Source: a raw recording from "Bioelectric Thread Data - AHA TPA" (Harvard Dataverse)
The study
The authors make fibrin threads seeded with human iPSC-derived cardiomyocytes (WTC-GCaMP6f) and 5% cardiac fibroblasts, meant to carry excitation between pieces of heart tissue, and map them optically.

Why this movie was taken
It is one of repeated trials on one thread, paced at 0.5-2 Hz or left unpaced; trials are not independent. Here pacing is 1.8 Hz: 15 pulses on the trigger channel, first at 0.30 s, then every 0.556 s; site logged as "top right". Culture was RPMI/B27 (inferred from file names); use of a contraction blocker is not recorded. Four panels show one field. Top: voltage-dye camera (di-4-ANEPPS), raw left, -dF/F (0-2%) right; motion and vibration make it an unreliable voltage readout. Bottom: GCaMP6f, raw left, dF/F (0-24.4%) right, bright = higher calcium. Channel identities are inferred. Change runs black-purple-orange-pale yellow against a running baseline (2 s top, 4 s bottom), lightly smoothed, damped in dim areas. 409 frames of 20 ms (averaged from 1 ms), 8.18 s, the whole recording; 60 µm per displayed pixel (12 mm panel). Motion is uncorrected; glow beside tissue may be scattered light.

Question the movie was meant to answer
Does calcium in the thread change during pacing, where and when, and how does any change relate in time to the stimuli?

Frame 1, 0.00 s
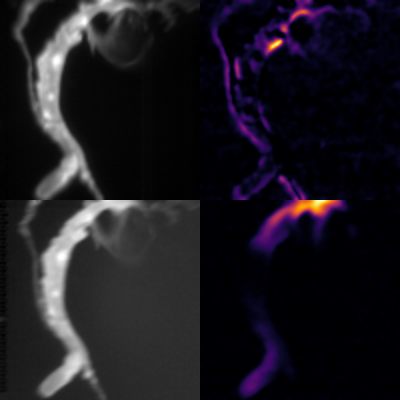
This is a fibrin thread packed with human iPSC-derived cardiomyocytes and a few cardiac fibroblasts, meant to work as a living cable between pieces of heart tissue. It runs as a thick curved bundle from the logged pacing side to a blunt far stub, with thin strands alongside it and at the far end. In cardiomyocytes generally, a depolarisation opens L-type calcium channels, the entering calcium triggers further release from the sarcoplasmic reticulum, and SERCA and the sodium-calcium exchanger then clear it. Gap junctions pass the excitation on to neighbouring cells. GCaMP6f reports the calcium step, with a lag. Pacing at 1.8 Hz will test whether each pulse produces a transient and whether it spreads along the whole thread.

The first logged pulse is still 0.30 s away, yet calcium is already raised. GCaMP6f change is strongest at the pacing-side end, fades along the curve, is nearly absent in mid-thread, and is weakly present toward the stub. None of the logged pulses can have caused that. In an unpaced trial of the same thread the cells stayed quiet for 5 s and beat once in 8 s, so this activity probably follows pacing that began before the recording, although a spontaneous beat is possible. One frame cannot show whether calcium is rising or falling, or whether the two raised regions share one wave. The voltage-dye signal follows tissue edges, suggesting movement rather than depolarisation.

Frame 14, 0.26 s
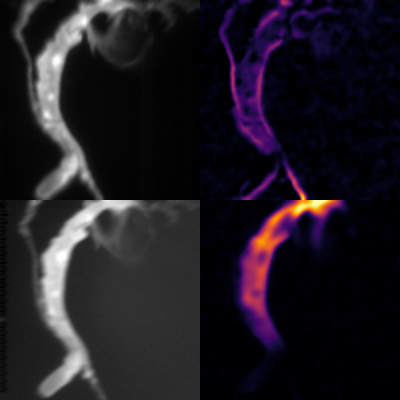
A calcium wave is travelling down the thread before the first logged pulse, probably launched by a pulse delivered before the recording began. Counting back one interval puts such a pulse at about -0.26 s, which fits: in a 1.9 Hz trial of the same thread, captured waves reach the junction with the stub about 0.58 s after their pulse. A spontaneous beat from the same side remains possible, although in an unpaced trial the one spontaneous beat began in mid-thread and spread both ways. From the pacing-side end, which stays high, the GCaMP6f rise moves around the curve and through mid-thread, nearly reaching the junction by 0.26 s. That is roughly 6-7 mm, or a little over 2 cm/s, far too fast for calcium diffusion. The cardiomyocytes are therefore probably relaying a depolarisation through gap junctions, each releasing its own calcium. Behind the front, calcium keeps climbing, reflecting release plus indicator lag.

Meanwhile the stub's weak signal fades almost completely. This settles the earlier question: the two raised regions were different phases, with the stub finishing an earlier transient, probably as SERCA and the exchanger cleared calcium. The source may lie beyond the field. Voltage-dye change still mostly follows edges, consistent with tissue movement. The first pulse, due at 0.30 s, will meet pacing-side tissue with calcium still raised, possibly still refractory.

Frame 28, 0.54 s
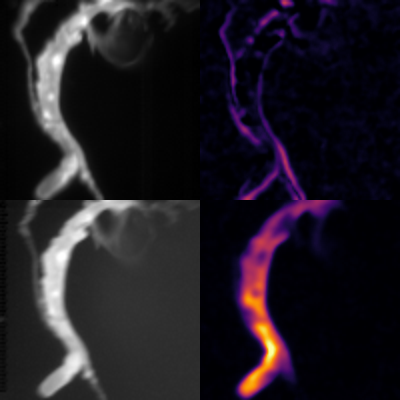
The calcium beat now runs the full length of the thread, and the first logged pulse, at 0.30 s, triggers no visible second wave. The front was already at the junction when the pulse came. It enters the stub by 0.36 s and nears its tip by about 0.40 s, at roughly the earlier speed, so conduction crosses the bend without obvious block. GCaMP6f then keeps rising in the junction and stub for another 100 ms or more, as release and indicator lag would predict.

Meanwhile the pacing-side end falls steadily, probably as SERCA and the exchanger clear calcium, with no inflection after the pulse. Those cells were probably still refractory, although a subthreshold stimulus would look the same. Recovery thus follows the order of activation.

A faint voltage-dye change inside the tissue, not just at its edges, also shifts toward the junction and then fades. In mid-thread and at the junction it rises about 0.04-0.08 s before the local calcium, the order expected of depolarisation and not of local contraction, so it probably includes depolarisation with movement added. The next pulse is due at about 0.86 s.

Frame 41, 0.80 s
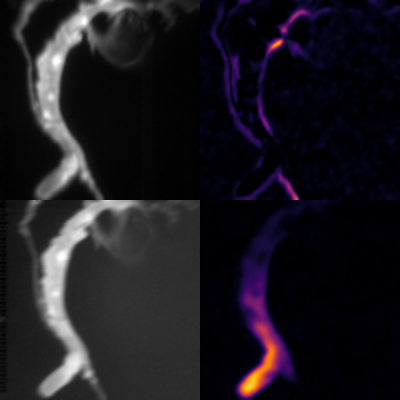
The thread is now relaxing in the order it was excited, and no second calcium wave starts. GCaMP6f change at the pacing-side end drops almost to baseline by 0.80 s and mid-thread follows, while the stub is still strongly raised. The junction starts falling after about 0.6 s, but the stub keeps rising until roughly 0.7 s. This lag is similar to the wave's travel time, so SERCA and the sodium-calcium exchanger are probably clearing calcium on a similar schedule everywhere, each region from its own activation.

Half a second after the first pulse there is still no response, so it failed to produce a wave rather than producing a delayed one. The pacing-side cells have nearly cleared their calcium and have probably regained excitability. The 0.86 s pulse will therefore help separate refractoriness from a subthreshold stimulus.

The voltage-dye change shifts from the curve's outer edge toward its inner edge, suggesting the thread is moving as it relaxes.

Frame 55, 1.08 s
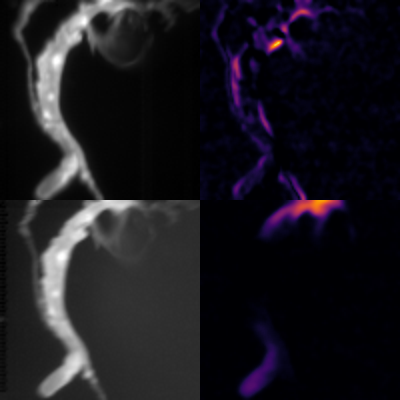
A second calcium wave is now starting at the pacing-side end, and its timing fits capture of the second pulse (about 0.86 s). GCaMP6f is still falling there at 0.84 s, turns upward by 0.90 s and climbs fastest at about 0.94 s, under 0.1 s after the pulse. The front then advances into the curve at roughly 2 cm/s, like the first beat, so it is probably the same gap-junction relay. Recovered excitability would explain why this pulse could succeed where the first failed.

This trial alone does not prove capture: the pattern at 1.08 s closely resembles that at 0.00 s, so a rhythm of about 1.1 s, close to two pacing intervals, was already running. But the thread does not beat that fast by itself in an unpaced trial, where it beat once in 8 s, so both beats are more likely captured from one continuous pulse train. The 1.41 s pulse may help test this.

Mid-thread has returned to near baseline ahead of the front, while the stub is still clearing its previous transient, so two beats occupy the thread at once. Voltage-dye change stays patchy and edge-bound, and cannot time the depolarisation.

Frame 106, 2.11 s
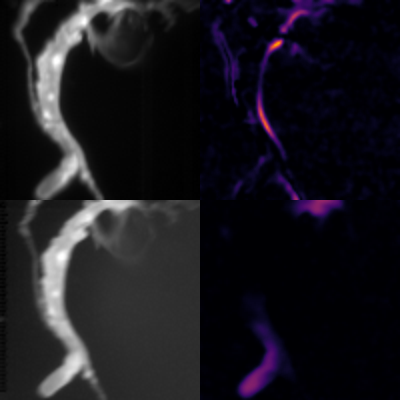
The thread has completed a second full-length beat and is starting a third, so it gives one beat for every two pulses. The second wave crosses mid-thread at about 2.2 cm/s, fills the stub by 1.60 s and clears in order of activation, with the junction and stub declining last. The 1.41 s pulse arrives while pacing-side GCaMP6f is near its peak and starts no second wave, as refractory cardiomyocytes would predict. The pulse at about 1.97 s finds that end back near baseline, and calcium is rising there again by 2.11 s, steepest about 0.1 s after the pulse, as in the second beat.

This fits 2:1 capture. The beats remain about 1.1 s apart, so a spontaneous rhythm at two pacing intervals would look the same here. Against that, a 1.9 Hz trial of this thread beats every 1.05 s, again two pacing intervals, and a 1.6 Hz trial beats once per pulse, every 0.625 s. The rhythm follows the stimulator.

Voltage-dye change again shifts inside the tissue toward the junction during the wave, leading local calcium by about 0.06 s, as depolarisation would; the later return to the inner edge is probably relaxation movement.

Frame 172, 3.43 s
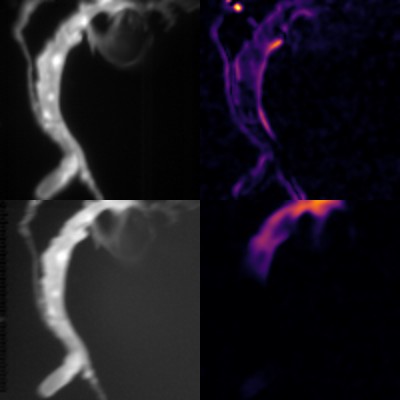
The thread completes its third full-length calcium beat and launches a fourth, still one wave for every two pulses. The third wave goes from the curve to near the junction between 2.33 and 2.55 s, about 2.2 cm/s, so gap-junction coupling appears to be holding steady. Junction and stub are the brightest regions by 2.77 s, and calcium then clears from the pacing side onward.

The pulse at about 2.52 s reaches pacing-side cells still loaded with calcium, and GCaMP6f there simply falls to near baseline by 2.99 s. Refractoriness again explains that failure. After the pulse at about 3.08 s, calcium rises there by 3.21 s and the new front is in the curve by 3.43 s, almost where the third was at 2.33 s.

The rise again comes about 0.1 s after the pulse. A delay this repeatable, in a thread whose beat interval also changes with the pacing rate between trials, makes 2:1 capture much the likeliest reading. Pacing that had started before the recording would explain why the 1.1 s rhythm was already present at the start.

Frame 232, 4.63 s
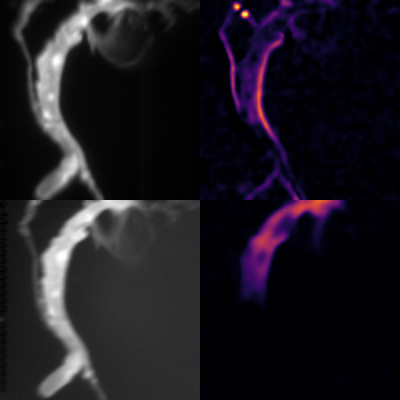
The thread completes its fourth full-length calcium beat, relaxes and launches a fifth, still one beat for every two pulses. The fourth front goes from the curve to near the junction by 3.63 s, about 2 cm/s, so conduction shows no clear slowing. The 3.64 s pulse arrives while pacing-side GCaMP6f is still high, and that end falls without a second rise. It is quiet at 4.03 s and still at 4.23 s, just after the 4.19 s pulse, but active by 4.43 s. By 4.63 s the stub has cleared and the fifth front is in the curve.

The front reaches the curve about 0.27 s after the pulse, the same delay as in the three earlier beats, although the pacing-side rise itself has slipped slightly, from about 0.10 to 0.13 s. Such phase-locking supports 2:1 capture.

Small spots, bright in raw GCaMP6f, show a smaller fractional change than their surroundings. In the lower spot the absolute rise is nearly as large as next to it, so its high resting signal accounts for most of the difference and it need not contain silent cells; the upper spot is too bright to judge. The wave passes both.

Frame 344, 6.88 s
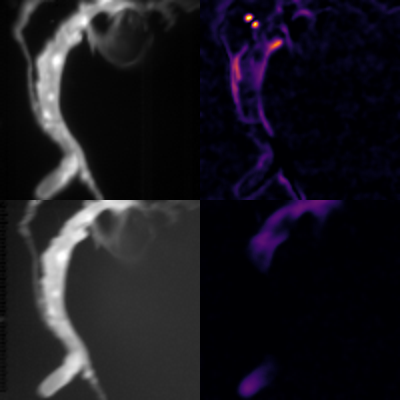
The thread leaves its one-beat-per-two-pulses pattern. The fifth wave fills the stub by about 5 s, but the 4.75 s pulse, which the earlier pattern would have skipped, now starts a sixth wave, steepest at the pacing-side end at 5.01 s. The pulse at 5.30 s starts a seventh. The pacing-side end therefore answers every pulse, rising 0.17-0.26 s afterward instead of about 0.1 s, as partly recovered cells would.

Conduction does not keep up. These waves reach the junction at about 4.79, 5.55 and 6.23 s, 0.60, 0.80 and 0.92 s after their pulses, with most of the added delay at the pacing-side end and in the upper curve, where the seventh wave slows to roughly 1.1 cm/s. The response to the 5.86 s pulse, rising from about 6.03 s, dies in the upper curve 3-3.5 mm along and never reaches mid-thread. Lengthening delay followed by a dropped beat is Wenckebach-like block, probably because the curve's cells had not recovered. After that pause, the 6.42 s pulse is followed by a new wave by 6.61 s, which enters the curve by 6.88 s.

Between the close beats raw GCaMP6f no longer falls to its resting level, so calcium is not fully cleared. The weaker GCaMP6f change at 6.88 s than at 4.63 s comes mostly from the running baseline.

Refractoriness cannot be a fixed interval here, since the pulse that captures comes no later after the preceding beat than those that failed.

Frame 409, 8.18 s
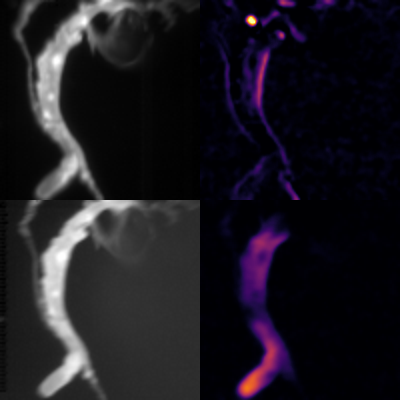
The thread keeps beating at the fast rate to the end, and the block seen at 6.2-6.5 s does not recur. The wave already in the curve reaches the junction's approach by 7.10 s, at about 2.2 cm/s, and fills the stub. Another rises at the pacing-side end from about 7.17 s and enters the stub by 7.9 s, and a third, rising there from about 7.75 s, has passed the curve and is entering mid-thread at 8.18 s while the pacing-side end has already cleared. Gap-junction relay therefore still works at this rate. Each new wave sets off while the stub is still clearing the last.

At the pacing-side end the beats are about 0.57 s apart and rise 0.19-0.22 s after the pulses at 6.42, 6.97 and 7.53 s, so capture there is 1:1. The first two fronts reach the junction 0.71 and 0.82 s after their pulses, so delay is lengthening again: the second crosses mid-thread at about 1.7 cm/s, as tissue that has not fully recovered would. The last pulse, about 8.08 s, did not start the present wave. Calcium clearly propagates in step with the pulses. With one beat in 8 s in an unpaced trial of this thread, a spontaneous fast rhythm is unlikely.

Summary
Coupled cardiomyocytes carry repeated calcium waves along this fibrin thread, always from the pacing-side end, around the curve and into the stub, at about 2.2 cm/s when rested and 1.1-1.9 cm/s when beats come close together. Gap junctions probably relay depolarisation, each cell releases its own calcium, and SERCA and the sodium-calcium exchanger then clear it in order of activation.

Nine waves reach the junction. The first five arrive near 0.30, 1.42, 2.54, 3.67 and 4.79 s, one per two pulses. Four more arrive near 5.55, 6.23, 7.13 and 7.79 s. One pacing-side response, rising from 6.03 s, dies in the upper curve. A tenth wave is entering mid-thread when the recording ends.

The first wave precedes the first logged pulse, but probably answers one given before recording began.

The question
Largely answered. Calcium clearly changes during pacing, all along the thread.

Through the fifth wave, the pacing-side end rises about 0.1 s after every second pulse. From the 4.75 s pulse it answers every pulse, with delays of 0.17-0.26 s. Junction delays are 0.56-0.60 s for the first five waves (counting an extrapolated pulse at about -0.26 s for the first), then 0.80 and 0.92 s, then a dropped beat, then 0.71 and 0.82 s.

Other trials of this thread support capture. Unpaced, it beat once in 8 s, from mid-thread outward. At 1.6 Hz it beat once per pulse with constant delay, and at 1.9 Hz once per two pulses. Beat interval thus follows the stimulator, and 1.8 Hz lies at the edge of what the thread can follow. A spontaneous rhythm is unlikely, although one unpaced trial is a small control and pre-recording pulses are inferred.

Inside mid-thread and junction tissue the voltage-dye signal leads local calcium by about 0.06 s in nearly every beat, so it probably contains depolarisation; edges and stub are dominated by movement.

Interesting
1. The thread shows Wenckebach-like block: delay lengthens over three waves, the next fails, and delay then shortens. The pacing-side end keeps answering every pulse, while block lies 3-3.5 mm along. Other cardiac work attributes 2:1 and Wenckebach rhythms to refractoriness and conduction block, and describes 1:1 near the pacing site with fewer beats farther away (PMC3630331). Fairly sure, since two other 1.8 Hz trials also drop a beat in the upper curve. Test with stepped rates and motion-corrected voltage mapping there.

2. At 1.8 Hz the thread can hold either 2:1 or 1:1 capture at its pacing-side end. It switches without any change in rate, and the first extra pulse to capture comes no later after the preceding beat than those that failed. Shortened refractoriness or a change in effective stimulus could explain this. Low confidence in the cause. Test by approaching 1.8 Hz from slower and faster pacing, and by raising the stimulus strength. The apparent fading of GCaMP6f transients during 2:1 beats is mostly the running baseline: raw changes stay nearly constant. At 1:1, calcium stops returning to rest between beats.

3. Conduction is slow: control iPSC-cardiomyocyte monolayers paced at 1 Hz gave about 9 cm/s in one study (PMC7844414) and 42-56 cm/s in another (PMC9239678). The thread's unpaced beat also ran at only about 2.5 cm/s toward the pacing side, so rapid pacing is not the cause there. Waves cross the sharp bend into the stub, while block occurs in the upper curve, so local coupling or excitability may matter more than geometry. Fairly sure of the slowness, unsure of the cause. Test by staining connexin-43, sodium channels and fibroblasts there.

